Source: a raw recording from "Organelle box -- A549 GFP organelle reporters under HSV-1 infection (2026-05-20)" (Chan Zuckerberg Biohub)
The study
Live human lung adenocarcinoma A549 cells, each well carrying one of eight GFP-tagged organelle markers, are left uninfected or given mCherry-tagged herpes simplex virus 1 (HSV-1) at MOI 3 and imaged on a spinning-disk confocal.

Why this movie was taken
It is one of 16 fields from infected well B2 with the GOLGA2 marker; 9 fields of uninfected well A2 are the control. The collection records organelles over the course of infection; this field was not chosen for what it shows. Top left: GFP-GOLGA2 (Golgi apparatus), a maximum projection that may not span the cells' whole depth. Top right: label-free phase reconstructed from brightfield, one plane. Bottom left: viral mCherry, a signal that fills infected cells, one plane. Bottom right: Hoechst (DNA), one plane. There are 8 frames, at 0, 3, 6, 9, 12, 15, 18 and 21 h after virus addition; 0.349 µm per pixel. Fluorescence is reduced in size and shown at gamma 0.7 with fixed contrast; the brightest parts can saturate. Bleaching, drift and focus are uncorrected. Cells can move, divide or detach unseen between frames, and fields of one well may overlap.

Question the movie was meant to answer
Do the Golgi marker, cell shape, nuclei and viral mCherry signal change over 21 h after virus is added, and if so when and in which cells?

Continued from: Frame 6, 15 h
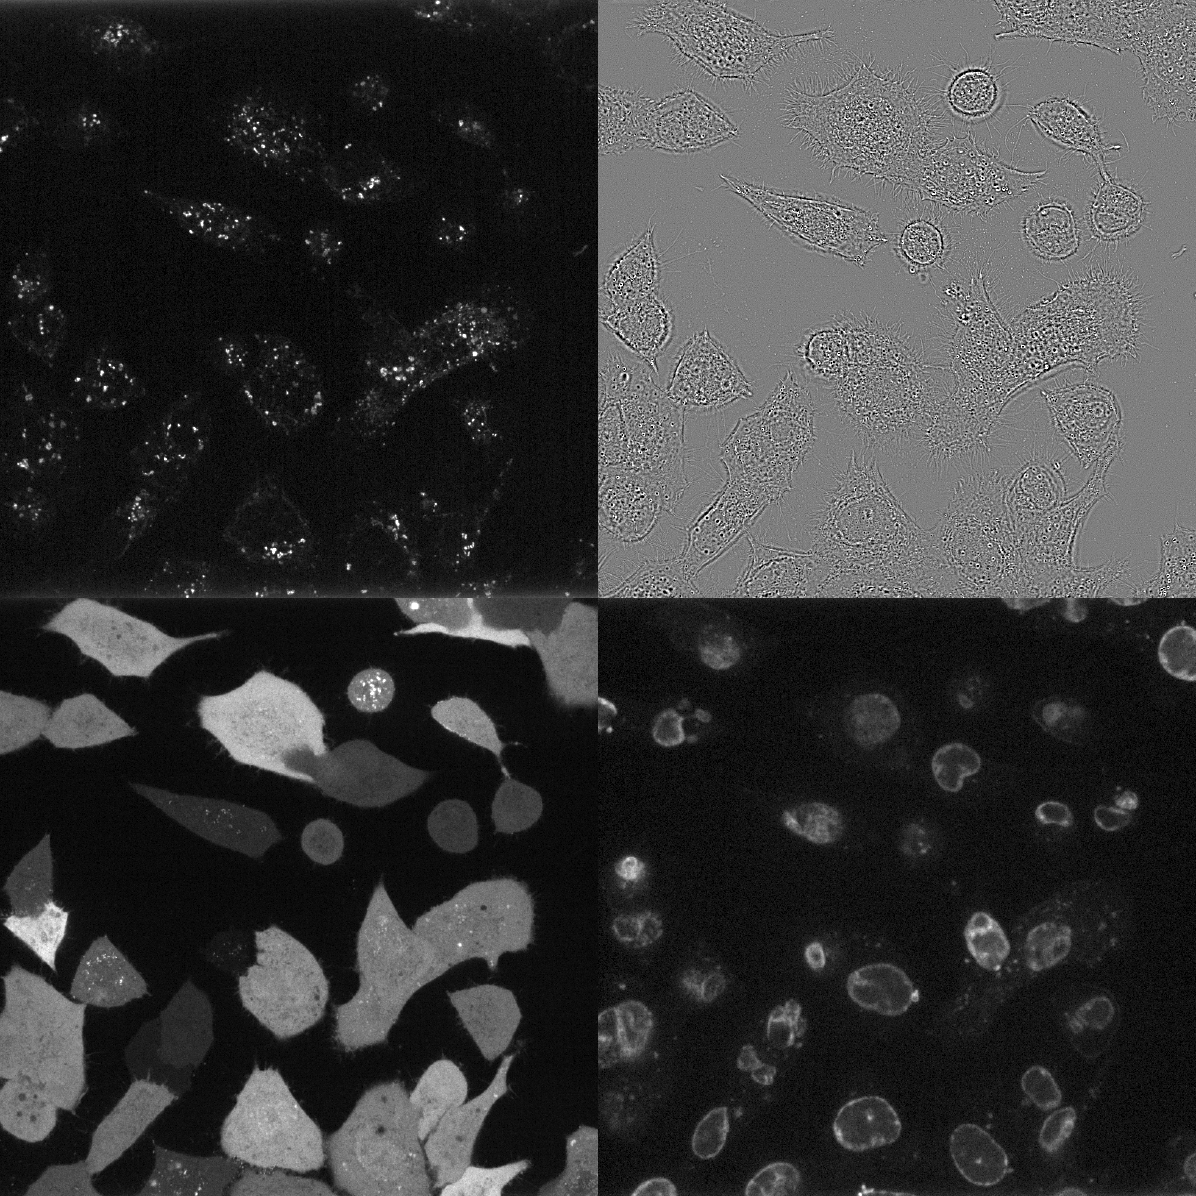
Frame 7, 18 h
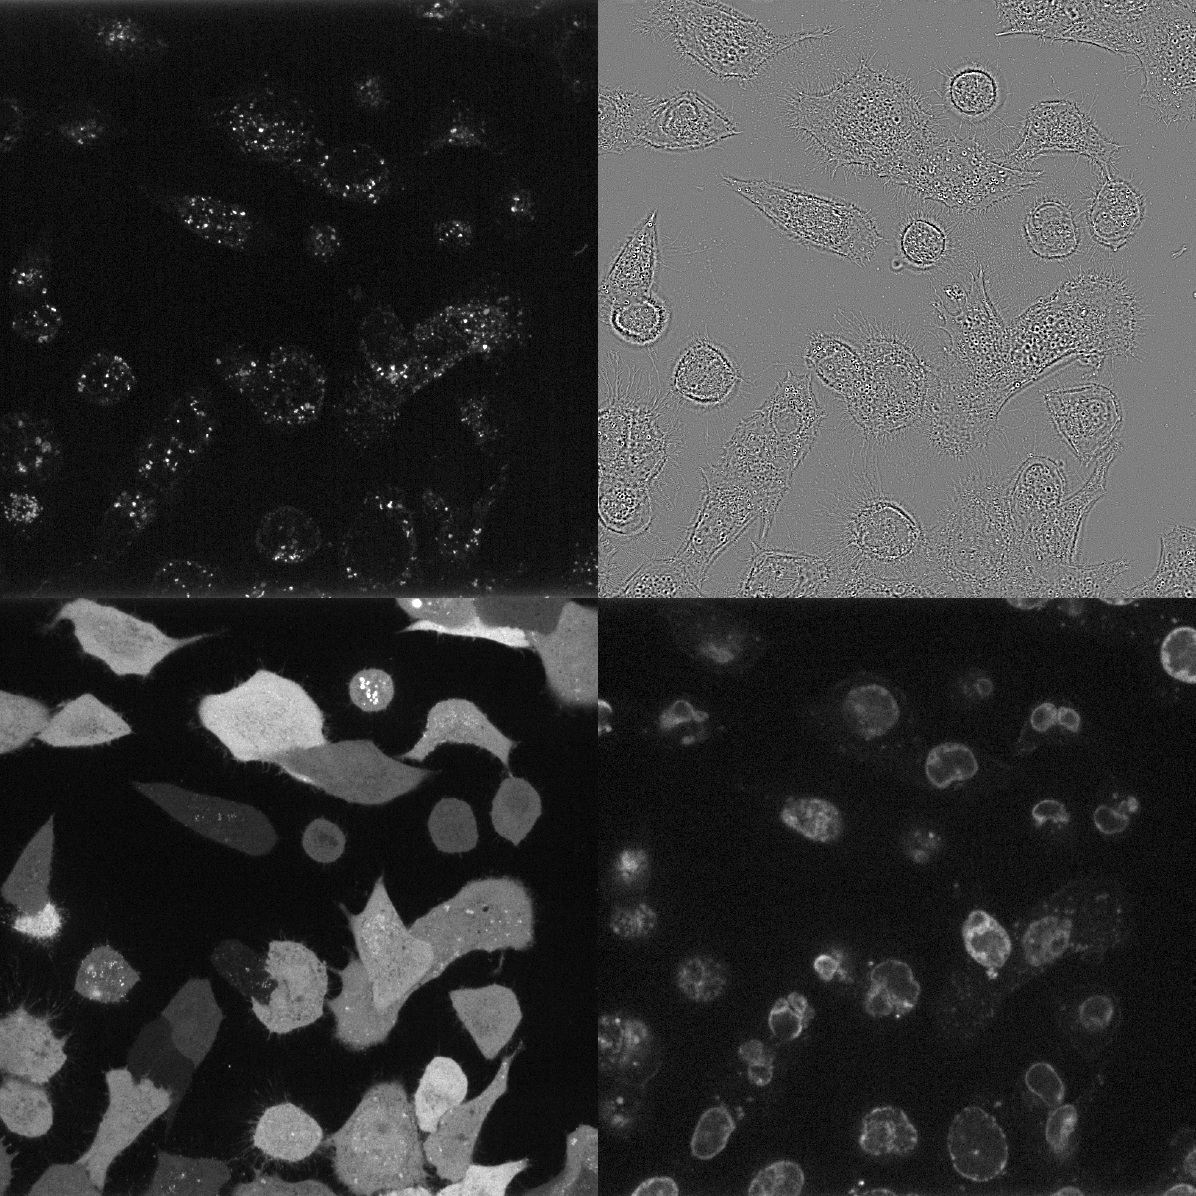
Late infection is now changing cell shape: several mCherry-positive cells contract, including the triangular cell and the bright lower cell, which leaves retraction fibres. The broadest cell at the left edge collapses most strikingly, from a spread sheet to a compact body bristling with fibres, and a small bright neighbour shrinks too. This fits HSV-1 cytopathic rounding, in which adhesion and cytoskeleton weaken, but it is not uniform: a small upper-right cell spreads into an arch. As the lower cell contracts, its smooth nucleus becomes crumpled. The oval cell's nucleus also becomes indented as its contracted neighbour elongates deeper into the notch, so mechanical stress on virus-altered nuclei is plausible.

Golgi dispersal still lags in some cells. The faint cell beside the bright upper one gains more mCherry as its GOLGA2 cluster opens into puncta around the nucleus, while the lower cell keeps part of its strip.

The crossing cell is now about a quarter brighter than the large one across a sharp boundary, further evidence against fusion. The round upper cell carries fewer separate bright mCherry spots without a larger total spot area, perhaps because lysosomes or protein aggregates holding the reporter have merged.

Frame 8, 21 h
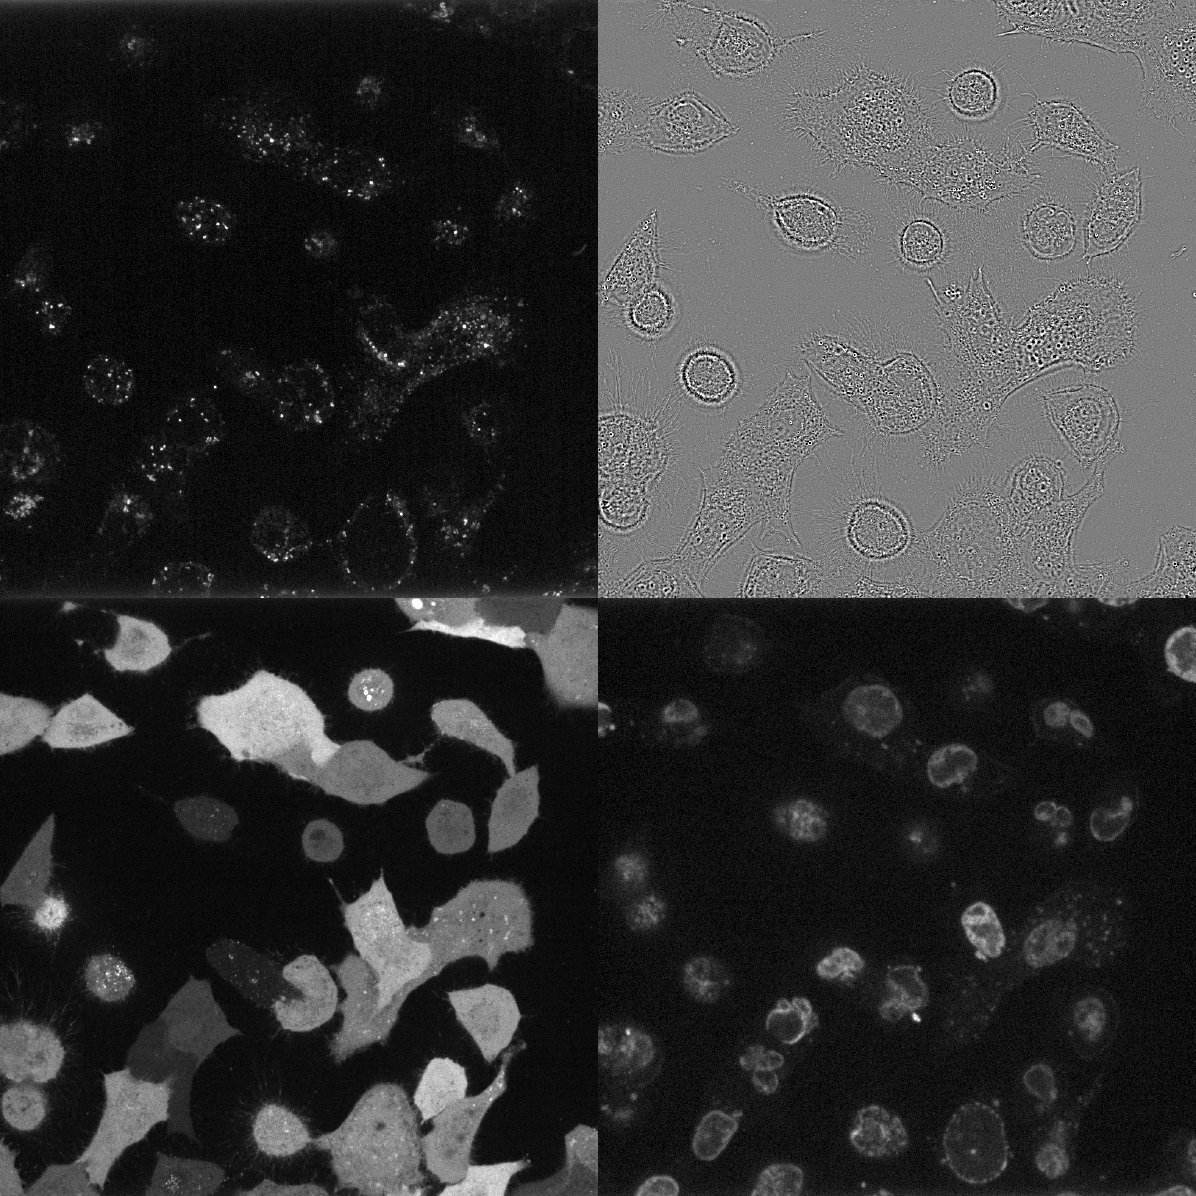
Cytopathic contraction now spreads to more cells, as adhesion and cytoskeleton probably weaken late in infection. The upper-left cell loses nearly half its spread area and retracts around a dimmer nucleus, leaving fibres behind, and the faint elongated cell shrinks by about half to an oval with trailing tails. Because that cell has little mCherry, reporter level alone does not predict shape collapse. The arched cell also loses one arm, so its spreading at 18 h was transient. Other infected cells stay spread, and no whole-cell loss of mCherry signals lysis.

The lower cell's lingering GOLGA2 strip has largely broken into puncta, so its Golgi dispersed late rather than resisting. Early cells hold their mCherry within about a tenth, consistent with a plateau, but several late starters still gain a fifth to two-fifths, so viral protein is still accumulating in them.

The contracted neighbour survives: it has elongated, its nucleus is larger and fuller, and it bends the oval cell into a crescent around a distorted nucleus. The bright upper cell extends a lobe over its neighbour, still without visible cytoplasmic mixing.

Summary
A549 cells normally keep their GOLGA2-marked cis-Golgi clustered beside the nucleus; HSV-1 takes over the nucleus for replication, then uses cellular membranes for assembly and exit. At 0 h most Golgi were compact, nuclei were textured and no cell showed mCherry. By 3 h four cells, plus one at the field edge, expressed faint mCherry. All four had loosened or lost GOLGA2 clusters, and two had rim-like Hoechst, probably because replication compartments were displacing chromatin. By 6 h about 40% of cells were positive and the island had come apart, with many cells contracting. Positive cells reached about three-quarters at 9 h and nearly all by 12 h. Early cells levelled off after 12 h, while late starters brightened through 21 h. Golgi scattering accelerated between 6 and 9 h and continued to 18 h, as nuclear rims spread and some contracted cells respread. From 18 to 21 h, some infected cells contracted or rounded on retraction fibres and some nuclei crumpled, yet others stayed spread. I saw no clear lysis or fusion here, although another field of this well has many nuclei gathered in one continuous mCherry area, which could be a syncytium.

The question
Yes, all four change. mCherry appears by 3 h and reaches nearly every cell by 12 h. GOLGA2 scatters from 3 h in early cells and by 21 h in a lower bright cell that held a strip at 15 h; the share of bright marker in large clusters falls from about 0.94 to 0.2. Hoechst rims appear from 3 h and are common by 12-15 h. Shape changes twice: contraction starting in some cells by 3 h and broad by 6 h, including mCherry-negative cells, then collapse at 18-21 h. Three uninfected fields make an infection effect likely: their cells stay mCherry-negative, keep clustered Golgi (about 0.94 or more), divide and spread to near confluence. Two other infected fields repeat the 6 h contraction and Golgi scattering. Hoechst halves by 6 h here but falls only about a fifth in uninfected fields, so bleaching alone is unlikely; contraction and focus may add to it. The fields come from only one well per condition, and three-hour gaps hide the order of events.

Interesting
1. Cells contracted by 6 h before showing mCherry, and some respread by 12 h. Uninfected cells instead kept spreading, so imaging alone does not explain it. Virus binding, early infection or a difference in handling between wells could. The shape change is clear, its cause is not. Compare mock inoculum and UV-inactivated virus, imaging every 10 minutes.

2. Golgi collapse was poorly matched to reporter level: early cells scattered GOLGA2 when mCherry was barely detectable, while the bright lower cell held a strip through 15 h, partly to 18 h. In other work, Golgi fragmentation came at a late stage (PMC7948757) and ICP0 dismantled microtubules (PMC2882321), so timing may depend on either. I am moderately confident. Image microtubules and a late viral protein with GOLGA2, with and without a viral DNA polymerase inhibitor.

3. Clumped or multilobed nuclei appeared at 6-12 h, and several remained at 21 h. Infection during division may spoil chromosome segregation: in other work, ICP0 degrades centromere proteins, and cells expressing it before mitosis stall and then divide without segregating chromosomes (PMC3447814). This is tentative, since some nuclei were lobed at 0 h, as in uninfected fields, and no mitosis was followed. Track labelled histones and spindles in cells infected with wild-type or ICP0-mutant virus.

